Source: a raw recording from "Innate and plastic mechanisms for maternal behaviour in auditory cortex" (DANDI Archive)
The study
The authors image calcium in excitatory or inhibitory neurons of the auditory cortex of female mice while playing tones, recorded pup distress calls and calls morphed in tempo. They ask how much of the cortex's sensitivity to pup calls is innate and how experience with pups and oxytocin shape it. 'Prototypical' calls have the most common interval between syllables.

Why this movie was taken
It is one of many recordings, made to compare responses before and after co-housing with a mother and litter. This is mouse NV60 (C57BL/6), a pup-naive virgin female at baseline; its co-housing, with playback of slowed calls, came later. Two-photon imaging in vivo, one grey panel: a calcium indicator (type not recorded) in excitatory neurons, brighter as calcium rises with firing. The session name lists calls j1a and j3a (non-prototypical) and j8a (prototypical); sound times are not stored, so no change can be tied to a call. The clip covers 59.14 s (232 frames, 3.9 per s), from raw frames 115-348 of 1220. Each frame is a running mean of 3 (0.8 s), lightly smoothed, with fixed contrast, so brief events are blurred. Motion and bleaching are uncorrected; scale and orientation are unknown. Not chosen for its content; it may be uneventful.

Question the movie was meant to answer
Do excitatory neurons in the auditory cortex of a pup-naive female change in calcium while prototypical and non-prototypical pup calls are played, and which cells do so?

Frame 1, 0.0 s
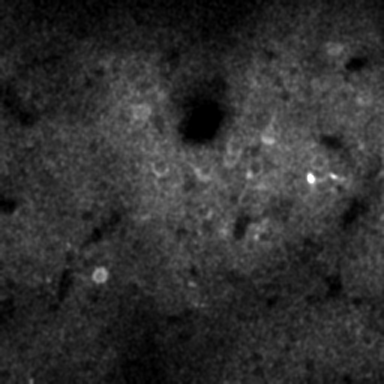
Excitatory neurons of the auditory cortex, probably pyramidal cells of the upper layers, sit here in a mesh of their own dendrites and axons, threaded by blood vessels. When such a neuron fires, voltage-gated channels admit calcium, which binds the indicator and brightens the cell; the signal then fades over a second or so as pumps clear it. The experiment probes whether a female with no pup experience already has neurons that respond to pup calls, and whether prototypical tempo matters, before co-housing can reshape the circuit.

At this moment most somata appear to be near resting calcium. Several show as faint rings, because the indicator fills the cytoplasm and is largely kept out of the nucleus, and they barely rise above the neuropil haze. One soma tapers into a process that is probably its apical dendrite. The large unlabelled gap and smaller dark patches are most likely vessels, which hold no indicator. The exception is a very bright compact body joined by a thin, beaded process to a second bright spot, plausibly a neurite, beside a dim ring-shaped soma. An isolated bright ring also stands out. A single frame cannot separate firing from heavy indicator expression or an unhealthy, calcium-loaded cell; only later change can.

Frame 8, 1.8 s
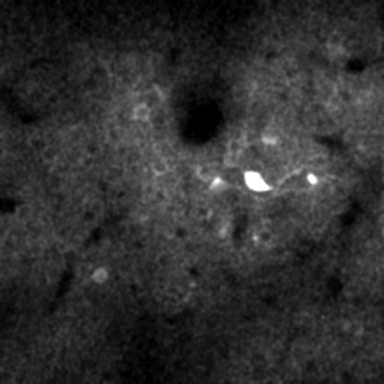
A spindle-shaped cell below the large vessel probably fires a strong burst. It is inconspicuous at 0.5 s, bright by 1.0 s and saturated by 1.8 s. A smaller body beside it brightens by 1.3 s, and a thin neurite becomes visible from the spindle's tip toward the bright spot noted earlier. Most of this rise comes while vessels and neighbouring rings largely keep their outlines, so calcium entering soma and neurite explains it better than a cell drifting into focus. A small depth shift begins only around 1.8–2.0 s, when the spindle is already bright.

The spot dims until about 1.0 s, then recovers by 1.8 s as the neurite lights up, so its signal is not constant; it is probably a labelled process taking up calcium again.

The isolated ring does the opposite: it fades steadily and becomes a dimmer, filled disc. It is probably clearing calcium from spikes fired just before or as the clip began, with a slight change of section altering its shape. The filled look of the spindle may reflect saturation. A link to calls cannot be tested here.

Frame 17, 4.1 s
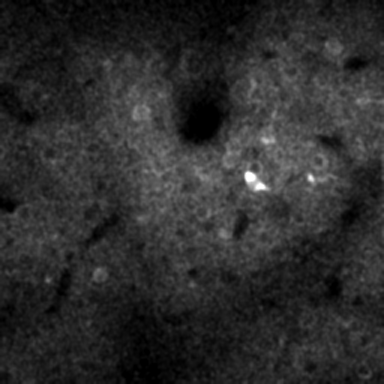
The spindle-shaped cell holds high calcium and then begins to clear it. It stays saturated through about 3.6 s, well after the small body beside it is largely lost (2.6 s) and the neurite has gone (3.1 s), and comes down over the following half second to two bright patches with a dimmer gap. Thin neurites are easily lost by a small depth change, whereas a soma about 10 µm across changes little with shifts of a few microns (PMC7318612). The tissue does shift briefly around 2.0–2.6 s, when an unlabelled vessel on the far side changes outline. By 2.8–4.1 s, however, the vessels and resting rings have largely regained their earlier form, so the spindle's fall is probably calcium clearance.

The compact bright spot peaks again near 2.6 s and shrinks in parallel, as expected of a process that took up calcium at about the same time.

The soma beside that spot becomes a clear ring, and a thin process, perhaps a dendrite, emerges from the small bright cell above the spindle. These cells are probably near rest and better focused rather than newly active. The isolated ring has faded to a faint disc, consistent with calcium returning to rest.

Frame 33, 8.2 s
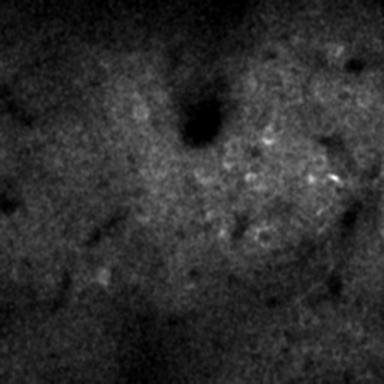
One excitatory neuron gives a clear brief burst. The soma touching the spindle-shaped cell, a faint ring at 4.1 s, brightens by 4.4 s, peaks at 4.6–4.9 s and is faint again by 5.4 s, while its outline and the nearby vessels stay the same. Spikes admitting calcium into the cytoplasm, but little into the nucleus, would look like this, and the steady anatomy makes a momentary depth jump unlikely. A distant soma across the large vessel likewise appears as a ring at 6.7–7.2 s and fades by 7.7 s, a weaker candidate.

The spindle does not simply stay bright. It declines to about 5.4 s, recovers a little around 6.1–6.4 s, then falls steadily and is nearly gone by 8.2–8.4 s. The fall starts around 7.4 s with vessels and rings unchanged, so calcium clearance after a little renewed spiking is the best reading.

A depth shift arrives only at its end, around 8.2 s: vessel outlines change, a ring-shaped soma sharpens beside the small vessel below the spindle, and a bright neurite segment and long thin processes enter the plane. The spindle's last traces may be lost partly for that reason.

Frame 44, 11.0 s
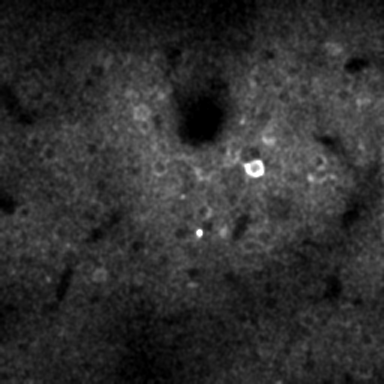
The excitatory neuron that flashed briefly at 4.6–4.9 s fires again, this time strongly. Its soma lies just beneath a small dark patch below the large vessel. The plane has returned from its shift by 9.0 s, when vessels regain their outlines and the bright neurite segment across the field fades. From 9.2 s the neuron's cytoplasm brightens stepwise, is a complete ring by 9.7 s, pauses until about 10.2 s, then climbs to saturation by 11.0 s around a still darker nucleus. At about 7 s, with similar anatomy, this soma was only a faint outline, so refocusing explains little of the rise. Successive groups of spikes admitting calcium would produce it, and most nearby somata do not brighten.

The small bright body touching it at 8.7–9.2 s is the spindle-shaped cell, which brightens slightly and fades by 9.7 s, perhaps a last weak discharge.

A compact spot beyond the small vessel appears at 10.5 s and saturates by 11.0 s. The surrounding anatomy barely changes, so this is probably calcium entering a thick neurite cut in cross-section rather than a labelled structure moving into focus.

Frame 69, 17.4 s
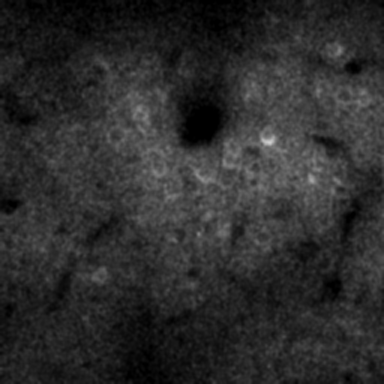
The excitatory neuron beneath the small dark patch completes a rise and fall that is best explained by firing. Its signal peaks around 12.0 s, when even the nuclear region looks filled, probably by saturation and out-of-focus light. It drops sharply, losing half its brightness in about 0.8 s, and remains a dim ring at 14.3 s and a fainter one at 15.4 s. The neighbouring vessels and rings stay recognisable, so clearance of calcium after a burst fits, and a small depth change around 13 s could only have added to the fall.

Two other somata brighten briefly and separately. One, far from the large vessel, is the distant cell that appeared at 6.7–7.2 s and now shows again at 12.0 s. The other is the isolated ring beside the narrow slanted vessel, faint since about 3 s, which peaks at 16.1–16.4 s. Each fades within about a second, so these are probably brief, sparse discharges.

The compact spot fades over roughly five seconds, slower than the soma, with small rebounds near 13.6 and 15.9 s, so renewed calcium entry probably prolongs it. Two small spots aligned with it at 12.0 s suggest a beaded neurite. Vessel outlines soften by 17.4 s, so drift may hasten its final loss, and may also explain the clearer ring of the soma above the fired cell.

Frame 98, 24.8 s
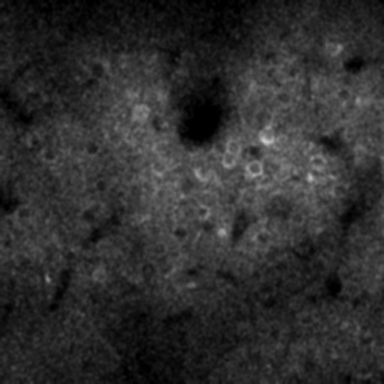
The excitatory population is mostly quiet here, with one neuron probably beginning to fire at the end. It is the same neuron, just below the small dark patch near the large vessel, that burst at 12.0 s. Since then its calcium has returned to rest: it is a dim ring around a dark nucleus at 21.0 s and barely stands out at 23.6 s. By 24.8 s its cytoplasm is clearly bright while its nucleus stays dark. The paired rings beside it sharpen too, so focus may contribute, but they brighten much less. Calcium entry during spiking is the better reading, and a decay at this focus would support it.

The tissue meanwhile makes brief excursions in depth, around 17.7 and 22.5 s, each undone within about a second. A small bright process beside the far slanted vessel is absent at 17.4 and 22.3 s but present at the other times sampled, and vessel outlines change with it. No soma lights up strongly during these excursions, which shows that a depth shift by itself does not produce bursts here. The persistently bright soma keeps its crescent of cytoplasm throughout, while its thin process, probably an apical dendrite, fades and returns. Its steady brightness suggests strong expression or raised resting calcium rather than discrete bursts.

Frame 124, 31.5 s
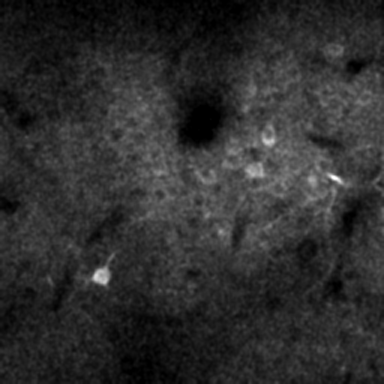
The excitatory neuron beneath the small dark patch fires its second strong burst of the clip. The rise that began at 24.8 s grows slightly to 25.3 s, fades briefly at 25.6 s and then resumes, so that by 27.1 s the soma is saturated, nucleus included. The momentary fade falls just after vessel outlines change, so a depth shift probably interrupted what may have been one continuous onset. The signal sags by 28.7 s and recovers at 28.9–29.4 s, when the dark nucleus reappears inside bright cytoplasm; a further group of spikes probably renewed the calcium. The ring then dims to a moderate level by 30.5 s. The paired neighbouring somata barely change, so calcium influx followed by clearance fits well.

At 31.5 s the plane shifts: vessels change shape, the fired cell looks like a blurred disc, and the bright neurite segment and long processes seen at 8.2 s return. The isolated soma beside the far slanted vessel, a dim ring until 31.2 s, brightens strongly and shows a process, probably a dendrite. The shift could expose that process, but the similar excursions at 17.7 and 22.5 s did not light this soma, so it is probably firing; its decay would help decide.

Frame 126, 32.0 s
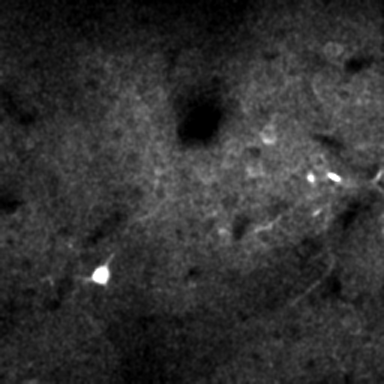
The excitatory neuron beside the far slanted vessel is probably firing, as its soma keeps brightening and saturates by 32.0 s. At 31.7 s its cytoplasm is brighter around a still slightly dimmer nucleus; then the whole soma looks filled, probably because saturation hides the nucleus. Its outline hardly changes and its likely dendrite stays in place without brightening comparably, as expected if calcium entry is strongest in the soma. A second, fainter process on the vessel side becomes clearer, however, so refocusing may add to the rise.

The plane is certainly still moving. The neuron that fired earlier beneath the small dark patch loses its outline, nearby rings blur, and the small vessel changes shape. Across the field, a compact spot saturates beside the bright neurite segment while thin, winding processes sharpen. The shift probably exposes the thin processes. It does not fully explain the spot and segment, which stayed dark in the excursions at 17.7 and 22.5 s and are still brightening as the plane starts to return. They are probably parts of one dendrite taking up calcium at nearly the same time as the distant soma. A smooth decay of the soma with its dendrite still visible would confirm firing.

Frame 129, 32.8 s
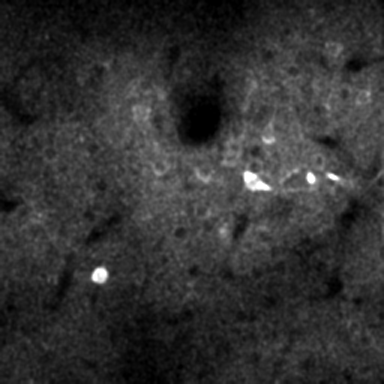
The spindle-shaped neuron bursts again. It is absent at 32.3 s, appears as two bright patches by 32.5 s and is largely saturated by 32.8 s. Over the same frames the cortex returns to its usual depth: the thin winding processes fade, vessels regain their outlines and several resting somata sharpen into rings. The spindle was not visible at this depth before the shift, so the return of the plane cannot by itself reveal it. Calcium influx is the better reading, as at 1.0–1.8 s, although averaging of successive frames blurs the exact onset.

Two faint, partly beaded processes now run between the spindle's tip and the compact spot, which stays saturated throughout. They resemble the neurite that lit up with the spindle's first burst, so they may belong to it; whether the spot does too is unclear, since it brightened about half a second earlier.

The neuron beside the far slanted vessel loses its dendrite by 32.5 s, while its soma stays bright as a rounder disc, barely dimmer by 32.8 s. Its brightness survives the return of the plane, so calcium is probably still high there. Its burst, the dendrite's and the spindle's thus begin within about a second of one another.

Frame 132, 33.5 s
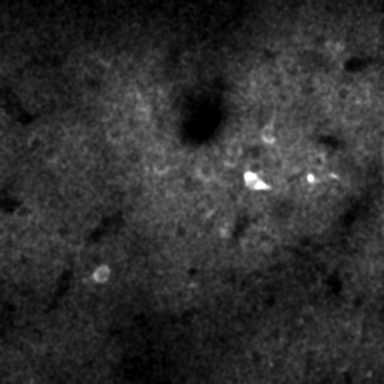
The excitatory neuron beside the far slanted vessel is now probably clearing the calcium that entered during its burst. Its soma falls from near saturation at 32.8 s to an intermediate level at 33.0 s, and by 33.5 s it is a dimmer ring around a darker nucleus, a half-fall in about half a second. The outline stays round and similar in size, and a short process reappears on its vessel side, so the cell has not simply left the plane. With the rise from 31.5 s, this makes a burst of spikes the best reading.

Depth drift may steepen the decline a little, because the tissue is still moving: the persistently bright soma changes from a crescent to a fuller ring, and the slanted vessel widens. The winding processes and bright neurite segment fade.

The spindle-shaped neuron peaks at about 33.0 s and is only just starting to decline, while the compact spot dims gradually. Two somata and a process are therefore at different stages of separate calcium transients, and the spindle, which fired last, is still high. Most other somata remain faint, so the activity is confined to a few cells.

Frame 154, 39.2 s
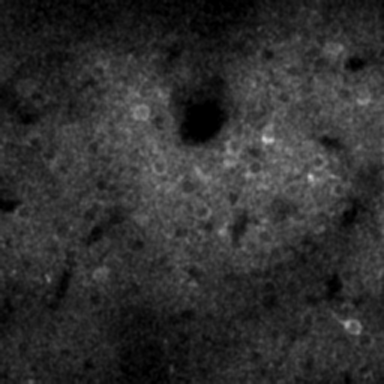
The spindle-shaped neuron clears the calcium from its burst. It falls from near saturation at 33.5 s to two separate patches by 35.3 s, is faint at 36.4 s and nearly gone by 37.4 s. The main fall halves in a little over a second, then pauses at 34.6–35.8 s, perhaps because a few more spikes sustain it. At 37.4 s nearby vessels have largely regained their earlier outlines, yet the spindle does not return, so it has not simply left the plane. The compact spot and neighbouring neurite brighten again briefly near 37 s, during a small movement, and may be weakly active.

The neuron beside the far slanted vessel reaches its resting level by about 35 s and is a faint disc from then on. It brightens slightly at 37.4–38.1 s, either a very weak discharge or a change in focus, so the late disc is not residual calcium from its burst.

Across the field from it, another excitatory neuron probably starts to fire. Inconspicuous at 37.4 s, its cytoplasm forms a dim ring at 38.1 s and is clearly brighter by 39.2 s, with a thin process, probably a dendrite. Because soma and process appear together, refocusing remains possible; whether it decays in focus will help decide.

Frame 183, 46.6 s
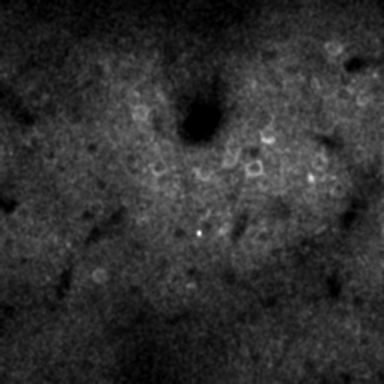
The excitatory neuron beneath the small dark patch probably fires again, but weakly. Its cytoplasm brightens around a dark nucleus at 43.0–43.3 s, fades to a dim ring at 44.0 and 45.3 s, then brightens again by 46.6 s. Neither rise saturates the soma, unlike the burst at 27.1 s, so fewer spikes may be admitting less calcium. Paired neighbours and other somata also change shape or sharpness, however, so refocusing may contribute to both rises.

The neuron with the thin process across the field dims by 40.5 s, when its ring is still recognisable, and is lost by 41.7 s. That fits a brief burst followed by clearance. The process is lost before the soma, during a small movement, so drift may add to the fading.

The neuron beside the far slanted vessel remains a faint ring or disc, probably near rest.

The tiny spot near the small vessel is the compact spot that lit up at 11.0 s. It rises from 44.5 s, saturates by 45.3 s and shrinks gradually to 46.6 s while the vessel beside it is stable. A neurite in cross-section admitting and clearing calcium a second time explains this better than a passage through focus, although a small shift accompanies its onset.

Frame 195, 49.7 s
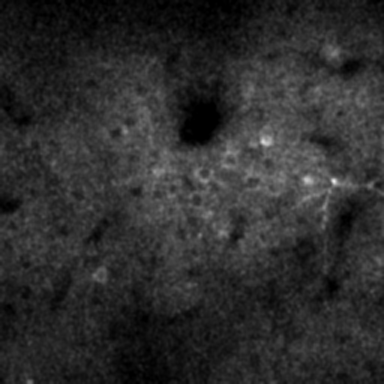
The excitatory neuron beneath the small dark patch probably finishes its weak burst. Its cytoplasm is brightest at 46.6–47.1 s and drops to a faint outline by 47.6 s, while the paired neighbours stay recognisable. It is still a dim ring at 49.2 s with the neighbours sharp, so calcium has probably fallen. The drop is faster than its clearance after 27.1 s, however, so drift may have steepened it.

A branching neurite near the far ring-shaped soma appears at 47.1 s, is reduced to a bright spot by 47.6 s and returns at 49.7 s with branches in similar places. Calcium would not normally clear so fast; brief depth shifts cutting through a strongly labelled dendritic branch point fit better, especially at 49.7 s, when vessels change shape and several rings blur. A curved process at 48.1 s runs from the bright body beside that soma toward the branch, so they may belong to one cell.

The persistently bright soma shows its probable apical dendrite clearly at 49.2 s, then becomes a disc as the plane shifts.

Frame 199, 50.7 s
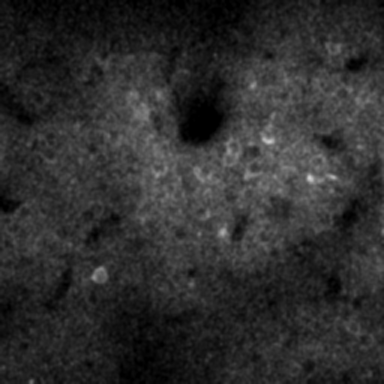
The excitatory cells are probably mostly near rest while the plane moves through them again. The branching dendrite is clear until 49.9 s, fragmented by 50.2 s and reduced to one short segment by 50.4 s. Vessels reshape over the same second and somata near the large vessel sharpen into rings, so the loss of the branches is a change of section rather than calcium clearance. A thin curved link between that segment and the compact bright body at 50.4–50.7 s supports the idea that they belong to one dendrite.

The neuron beside the far slanted vessel probably fires weakly. Its ring brightens by 49.9 s, is brightest around 50.2–50.4 s with its nucleus partly filling in, and is dimmer by 50.7 s. The rise coincides with the shift, so refocusing may contribute, but the soma is still brighter than before the shift at 50.7 s, when vessels and rings have regained their usual outlines. A small calcium rise now clearing fits that better.

The neuron beneath the small dark patch returns as a dim ring beside its sharp paired neighbours, consistent with low calcium after its weak burst. The persistently bright soma regains its crescent and probable apical dendrite.

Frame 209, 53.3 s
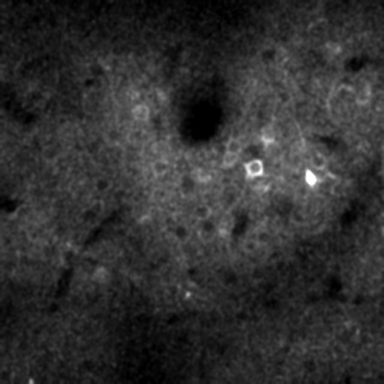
The excitatory neuron beneath the small dark patch fires strongly again. Its cytoplasm is a faint, partial outline through 52.7 s, then a saturated ring around a still dark nucleus by 53.3 s. The paired neighbours do not brighten, so calcium has entered this cell and not the tissue around it. Its angular corners are probably dendrite bases. The plane shifts slightly at the same time: long winding processes and a curved process across the field appear, and the slanted vessel lengthens. That movement is smaller than those at 31.7 and 49.9 s, so refocusing probably sharpens the ring rather than creating it; its decay is not yet seen.

The compact body beside the far ring-shaped soma climbs from dim at 52.0 s to saturation by 52.7–53.0 s, slightly before that neuron brightens. It was much dimmer in earlier frames with similar anatomy, so this is probably calcium entering a dendrite, here without a comparable rise in the segment it was linked to at 50.4 s. The two rises may share an input, but the movie does not show one.

The neuron beside the far slanted vessel dims to a ring by 52.0 s with its outline intact, supporting clearance after a weak burst; its later blur at 53.3 s probably includes drift.

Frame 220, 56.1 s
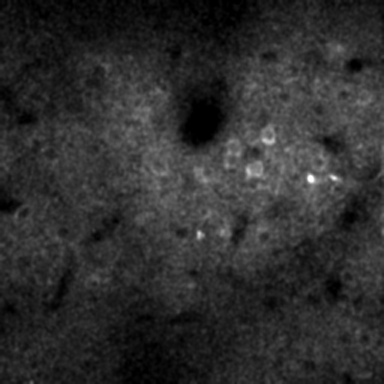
The excitatory neuron beneath the small dark patch holds high calcium, then clears it, completing another burst. Its cytoplasm stays near saturation from 53.5 to 55.0 s, with the nuclear region partly filling in by 54.8 s, then dims at 55.6 s and is a pale disc by 56.1 s. The winding processes leave the plane by 53.8 s, yet the soma stays bright, so refocusing cannot explain its brightness. Continued spiking probably sustained the plateau. The paired neighbours remain dim but recognisable through the decline, though drift may have steepened its end: at 56.1 s the persistently bright soma changes from a crescent to a fuller ring.

The compact body beside the far ring-shaped soma shrinks and dims smoothly from about 54 to 55.3 s while the anatomy is steady, so it too is probably clearing calcium, though its core stays bright. From 55.8 s it brightens again and a second bright segment joins it by 56.1 s. The two were linked by a thin curved process earlier, so a new calcium rise in one dendrite is likely, with the small movement perhaps adding to it.

The spot near the small vessel lights up for a third time, appearing by 54.0–54.3 s, peaking near 54.8 s and weakening by 56.1 s, again with little change around it. It is probably an active neurite cut in cross-section.

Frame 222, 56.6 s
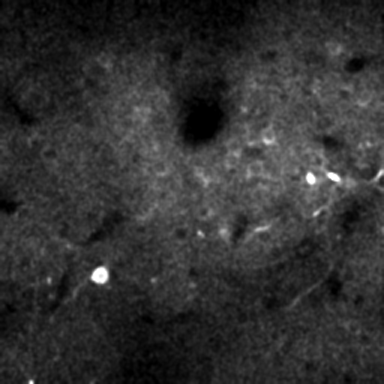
The excitatory neuron beside the far slanted vessel probably fires strongly again. Its soma is barely visible at 56.1 s, a bright cytoplasmic ring around a darker nucleus at 56.3 s, and saturated almost throughout by 56.6 s, with a thin process, probably a dendrite, on its vessel side. Averaging probably stretches an even sharper onset.

A depth shift accompanies this rise, as it did at 31.5 s: long processes reappear and the vessels change outline. Refocusing could therefore help expose the soma. However, similar processes appeared at 53.3 s without this cell lighting up, and the larger shifts at 17.7 and 22.5 s left it dark, which favours added calcium. The two bright segments beside the far ring-shaped soma brighten together at nearly the same time, so the dendrite they probably belong to is again active alongside this neuron. Brain motion and firing could also share a cause, such as the animal moving.

The neuron beneath the small dark patch falls to a dim ring by 56.3 s while its paired neighbours remain recognisable, supporting continued clearance. All these rings then blur by 56.6 s, so its final fading is probably drift.

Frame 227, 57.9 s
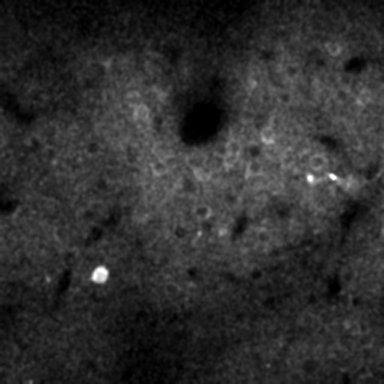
The excitatory neuron beside the far slanted vessel keeps its calcium high after its burst and probably only starts clearing it at the end. Its soma is saturated throughout, nucleus included, from 56.8 to 57.3 s, begins to dim by 57.6 s and is below saturation by 57.9 s, with a similar outline. The probable dendrite fades by 57.3 s along with the long processes across the field, as the plane shifts back. The soma outlasting them argues against refocusing as the main cause of its brightness, though drift may contribute to the late dimming.

The neuron beneath the small dark patch returns as a dim outline while its paired neighbours sharpen, so its calcium has probably fallen back near rest. The far ring-shaped soma also becomes a complete, dim ring, more likely in focus than firing. The two bright segments beside it shrink smoothly and together, and both are still well above their resting brightness at 57.9 s, when the plane is back at its usual depth. Calcium clearing from one dendrite, lit along two stretches, fits this best; the bright neurite farther out probably fades mainly because it leaves the plane.

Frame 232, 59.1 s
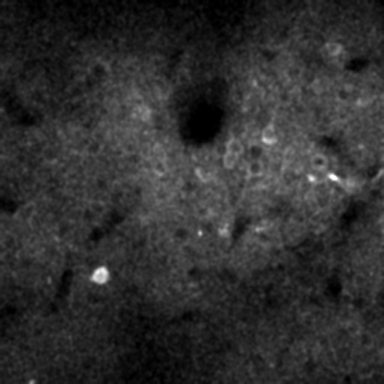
The excitatory neuron beside the far slanted vessel still has raised calcium when the clip ends, and it is probably being renewed. Its soma dims to about 58.6 s and its darker nucleus re-emerges, but the cytoplasmic ring brightens again by 59.1 s. A depth shift around 58.4–58.9 s explains part of the dip. Yet after its burst near 32 s this cell lost half its signal in about half a second, so a soma this bright a second and a half after leaving saturation suggests continued or renewed spiking.

The plane dips away and back over the same second: the far ring-shaped soma and paired somata blur around 58.4–58.6 s, then sharpen. The neuron beneath the small dark patch returns with them as a dim ring, consistent with low calcium. One bright segment thins at 58.4 s and recovers, showing a taper into a hazy, rounded body that may be its parent soma. Drift probably explains most of that reversal.

Across the clip, this pup-naive female shows sparse bursts, best supported in these two neurons and the spindle-shaped cell, with transients in a dendrite as well. Some begin within about a second of each other, so they are not clearly independent. Without sound times, none can be called a pup-call response or compared between call types.

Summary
Excitatory neurons fire, voltage-gated channels admit calcium, the indicator brightens, and pumps then clear the calcium. In this pup-naive cortex, most somata stay near rest as dim cytoplasmic rings, while a few burst, each several times. The neuron beneath the small dark patch, just below the large vessel, flashes briefly at 4.6–4.9 s, bursts strongly from 9.2 s with a peak near 12.0 s, bursts again at about 26–30 s, fires weakly near 43.3 and 47 s, and holds a plateau from 53.5 to 55.0 s. The isolated neuron beside the far slanted vessel is already dimming as the clip opens, fires weakly near 16.3 and 50.2 s and strongly at 31.5–32.8 and 56.3–57.3 s, and is brightening again at 59.1 s. The spindle-shaped cell bursts at 0.8 s, lasting until about 8 s, and at 32.5 s, lasting until about 36.5 s. A dendrite, seen as a compact body and a neighbouring segment, and a separate neurite spot near the small vessel also rise and decay.

Brain motion in depth comes as brief excursions, most lasting about a second (largest near 17.7, 22.5, 31.7 and 49.9 s), after which the same vessels and rings return. They expose thin processes and blur rings, but they do not account for the multi-second somatic rises.

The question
Partly. Some excitatory neurons do change in calcium during the session. The best supported are the neuron beneath the small dark patch, the neuron beside the far slanted vessel and the spindle-shaped cell, which rise quickly and decay with the anatomy largely steady while neighbouring rings change little. Two weaker candidates are a distant soma that shows briefly near 7 and 12 s and a soma with a thin process at 38–40 s.

The movie does not show whether these are responses to pup calls, or whether prototypical tempo matters, because sound times are missing and spontaneous firing would look the same. In another baseline clip of this field, made with prototypical calls, both ring-shaped neurons burst too, so their activity is not peculiar to this call set; that clip also lacks sound times. A count of active cells remains unreliable because processes and faint rings move through focus, and one baseline clip cannot show an effect of experience.

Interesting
1. Several transients start close together: the dendrite and the far neuron at 31.5 s and the spindle at 32.5 s; the compact body and the neuron beneath the dark patch at 52.5–53.0 s; the compact body, its neighbouring segment and the far neuron at 55.8–56.3 s. Movements accompany them. A shared sound, arousal or movement could drive both, or the overlap could be chance. Confidence is low, since larger shifts at 17.7 and 22.5 s came without bursts. Sound times, with running, face and pupil recordings, would test it.

2. The active cells clear at different rates: after strong bursts the signal halves in about 0.5 s in the far neuron (after 32.8 s), 0.8 s in the neuron beneath the dark patch and 1.0–1.3 s in the spindle. Continued spiking, different calcium buffering or different indicator levels could explain this. Confidence is moderate that the decays differ and low for the cause, because peaks are saturated and frames are averaged. Targeted electrical recording during imaging would separate spiking from clearance.

3. The compact body and neighbouring segment are joined by a thin curved process and often brighten together, so they are probably one dendrite; at 53 s the body brightens almost alone, hinting at local calcium entry. Confidence is low, since a slight change in depth could hide the segment. A depth stack and fast volumetric imaging with a calcium-independent marker would trace the parent cell and test whether calcium rises locally.

